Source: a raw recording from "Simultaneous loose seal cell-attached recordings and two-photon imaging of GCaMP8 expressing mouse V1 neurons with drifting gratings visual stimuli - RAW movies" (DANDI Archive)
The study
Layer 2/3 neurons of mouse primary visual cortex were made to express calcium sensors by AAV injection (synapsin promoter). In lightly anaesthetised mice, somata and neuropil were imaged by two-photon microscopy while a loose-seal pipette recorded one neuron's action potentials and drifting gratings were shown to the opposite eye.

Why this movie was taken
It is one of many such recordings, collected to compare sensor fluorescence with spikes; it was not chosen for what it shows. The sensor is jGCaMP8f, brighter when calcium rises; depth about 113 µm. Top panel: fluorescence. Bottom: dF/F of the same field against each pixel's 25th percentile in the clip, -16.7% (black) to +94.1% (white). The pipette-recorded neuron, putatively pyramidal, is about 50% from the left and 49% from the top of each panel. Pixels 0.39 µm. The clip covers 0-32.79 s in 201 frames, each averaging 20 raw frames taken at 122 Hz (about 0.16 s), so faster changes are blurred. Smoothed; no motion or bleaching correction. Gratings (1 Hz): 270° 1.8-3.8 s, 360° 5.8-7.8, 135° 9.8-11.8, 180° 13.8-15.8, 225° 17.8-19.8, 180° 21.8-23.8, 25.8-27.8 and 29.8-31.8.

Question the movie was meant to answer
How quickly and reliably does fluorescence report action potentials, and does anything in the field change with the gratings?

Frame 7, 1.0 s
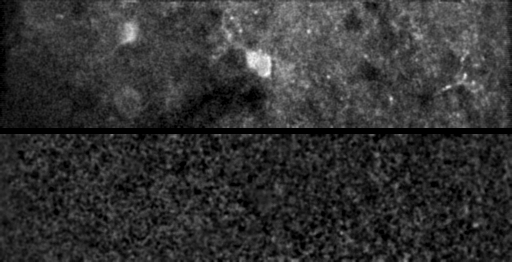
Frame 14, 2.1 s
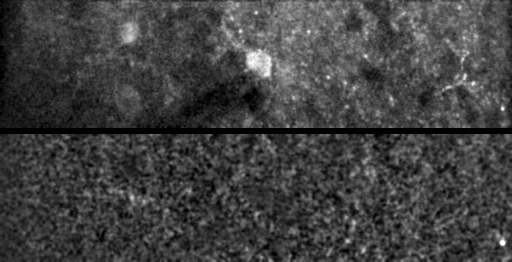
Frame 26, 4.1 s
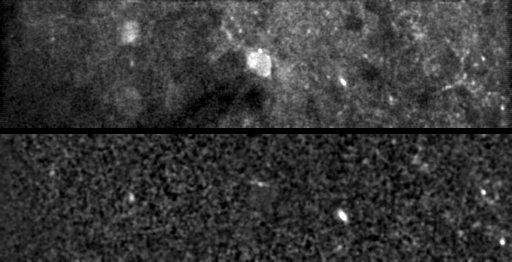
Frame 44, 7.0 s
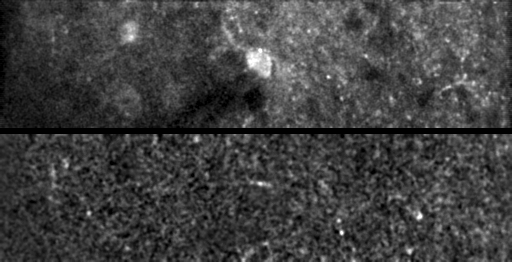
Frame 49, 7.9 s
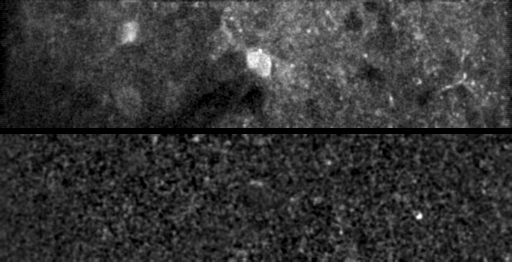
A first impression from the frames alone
A third, unreported co-active pair: the soma-ward beads and the branched neurite tend to light together. Seen: both rise at about 0.3 s (Note 1), 4.6 s, and 13.1-14.6 s, with fainter joint brightening around 7.4, 11.1, 26.1 and 30.2 s; both are low near 8.4-9.3, 16.7-17.7 and 20.5 s. The joint rises include blanks, so the pair follows a schedule different from the strip/bead row and from the two distant spots. The notes treated the beads and neurite separately. Inference: the beads may be an axon of the neurite's cell, possibly contacting the recorded neuron, or both may follow one network state. The recorded neuron does not fire during these rises. The neuropil often rises too, so shared brightness is the main alternative.

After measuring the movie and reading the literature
Two distant nerve-fibre segments flicker as one
In one 33-second recording, a row of beads beside the recorded nerve cell and a fibre about 90 micrometres away brightened together in 7 of 9 episodes, even after the glow of surrounding tissue was removed, most simply because they are pieces of one axon, although the connection itself was not seen.

Three things are missing: a z-stack, the 122 Hz data, and any visible fibre joining the two structures. A path test did not beat its controls. Common identity is therefore inference.

The co-activity is real. In this one clip the beads beside the recorded soma and the lower limb of a neurite some 90 µm away rise together in 7 of 9 limb episodes and 7 of 9 bead episodes, against a chance mean of 15% and maximum of 44%. Their traces correlate at 0.96 raw and 0.83 after own surround, global signal and shift are removed (null maximum 0.21). Each third of the clip gives 0.82-0.85; high-pass filtering at 1 s leaves 0.79; removing the top 10 or 20 components of 92 other active spots leaves 0.79 or 0.72. Grating-free frames give 0.87.

The relation is specific: the limb's signal recurs in the beads, one spot just past the recorded soma, and two spots at the far left, while the best of 72 other spots reaches 0.36. The previously noted strip and left bead row form a separate pair (0.77).

Several results narrow the claim. The listed rises near 7.4, 11.1 and 30.2 s are mostly shared neuropil. The neurite's distal upper branch does not take part. Individual spots correlate at 0.41-0.57, or 0.04-0.39 with a harsher surround. The two traces keep some unshared, non-random structure. Averaging 20 frames hides fast differences and can raise the correlation.

The simplest explanation is one neuron's varicose axon crossing the plane (about 70%); separate cells under common drive remain possible (about 24%). The recorded neuron is an unlikely source, as it stops spiking at 3.9 s and its soma does not follow. Whether the beads contact it is untested.

The pair cannot be sought elsewhere. Distant pairs beyond chance occurred in 3 of 4 assessable movies (24/460, 7/38, 5/954 and 0/94 pairs), with a scan of limited sensitivity; the same-mouse movie was ruined by motion. So strongly coupled distant spots are not peculiar to this field.

That disconnected, distant ROIs can belong to one axon and are grouped by high zero-lag correlation is standard (PMC12121936); boutons of one axon share most but not all transients (PMC12488484). The source paper does not analyse neurites in the passages read. What remains new is this one instance: a clean example of an ordinary phenomenon.

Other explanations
1. Different neurons sharing one input or network state (about 24%). For: both traces follow global neuropil (0.77 each); other far pairs are strong too; residual structure. Against: r stays 0.72-0.83 after removing 1-20 components of 92 other spots, and the limb's schedule is not that of other spots.

2. Neuropil or global brightness (under 3%). For: raw traces follow neuropil and three listed rises are mostly neuropil. Against: richer model still gives 0.87.

3. Motion, slow focus drift or display artefact (about 2%). Against: high-pass at 0.5-1 s keeps 0.70-0.79, thirds agree, adjacent structures do not co-vary. Motion did ruin the same-mouse comparison movie.

4. Processes of the recorded neuron (under 1%). Against: spikes and soma do not match.

5. Astrocytic signal (about 1%). Against: synapsin promoter, beaded form, joint fast changes.

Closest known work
Nearest, PMC12121936 (opened): subcellular two-photon pipeline stating that axons and dendrites come in and out of the field so that one structure appears as disconnected, distant ROIs; groups ROIs by zero-lag correlation of about 0.7-0.8. Same appearance and logic; differs in being CA3 axons in CA1 of behaving mice, with two environments as an identity check. What is left as new: only this instance in V1 with jGCaMP8f, with one recorded neuron shown not to follow it.

PMC12488484 (opened): boutons on one corticostriatal axon share most transients but some are bouton-specific; compatible with the small unshared part here.

PMC6664352 (opened): review; action potentials reliably evoke bouton calcium, amplitude varies between boutons.

PMC8918919 (opened): LPN boutons in V1 with ring subtraction; passages read do not group distant pieces.

PMC10060165 (opened): source paper; no neurite analysis found.

PMC5792425 (abstract only): correlated L2/3 activity after visual deprivation; not this pairing.

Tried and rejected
- Neuropil, shift, slow drift, one dominant event and shared activity of other spots: each removed without losing the correlation.
- Continuous axon between the pieces: a difference image suggested weak spots rightward from the soma, r about 0.3-0.4, but peak counts (11, null maximum 14) and the path test failed. Not claimed.
- First cross-movie scan: insensitive to this pair, replaced.
- Single-pixel limb seed: weak map; ROI averaging needed.
- Registration failed on a version error and was replaced.
- Grating tuning: not testable; only 180 degrees was repeated.
- Lags under 0.16 s and z-tracing: not testable.

Processing: averaging 20 raw frames hides fast differences between the two and so can raise r. The 0.8 px smoothing cannot couple points 90 µm apart. Clip choice could flatter r, though the thirds agree. The dF/F panel was not used for measurement.

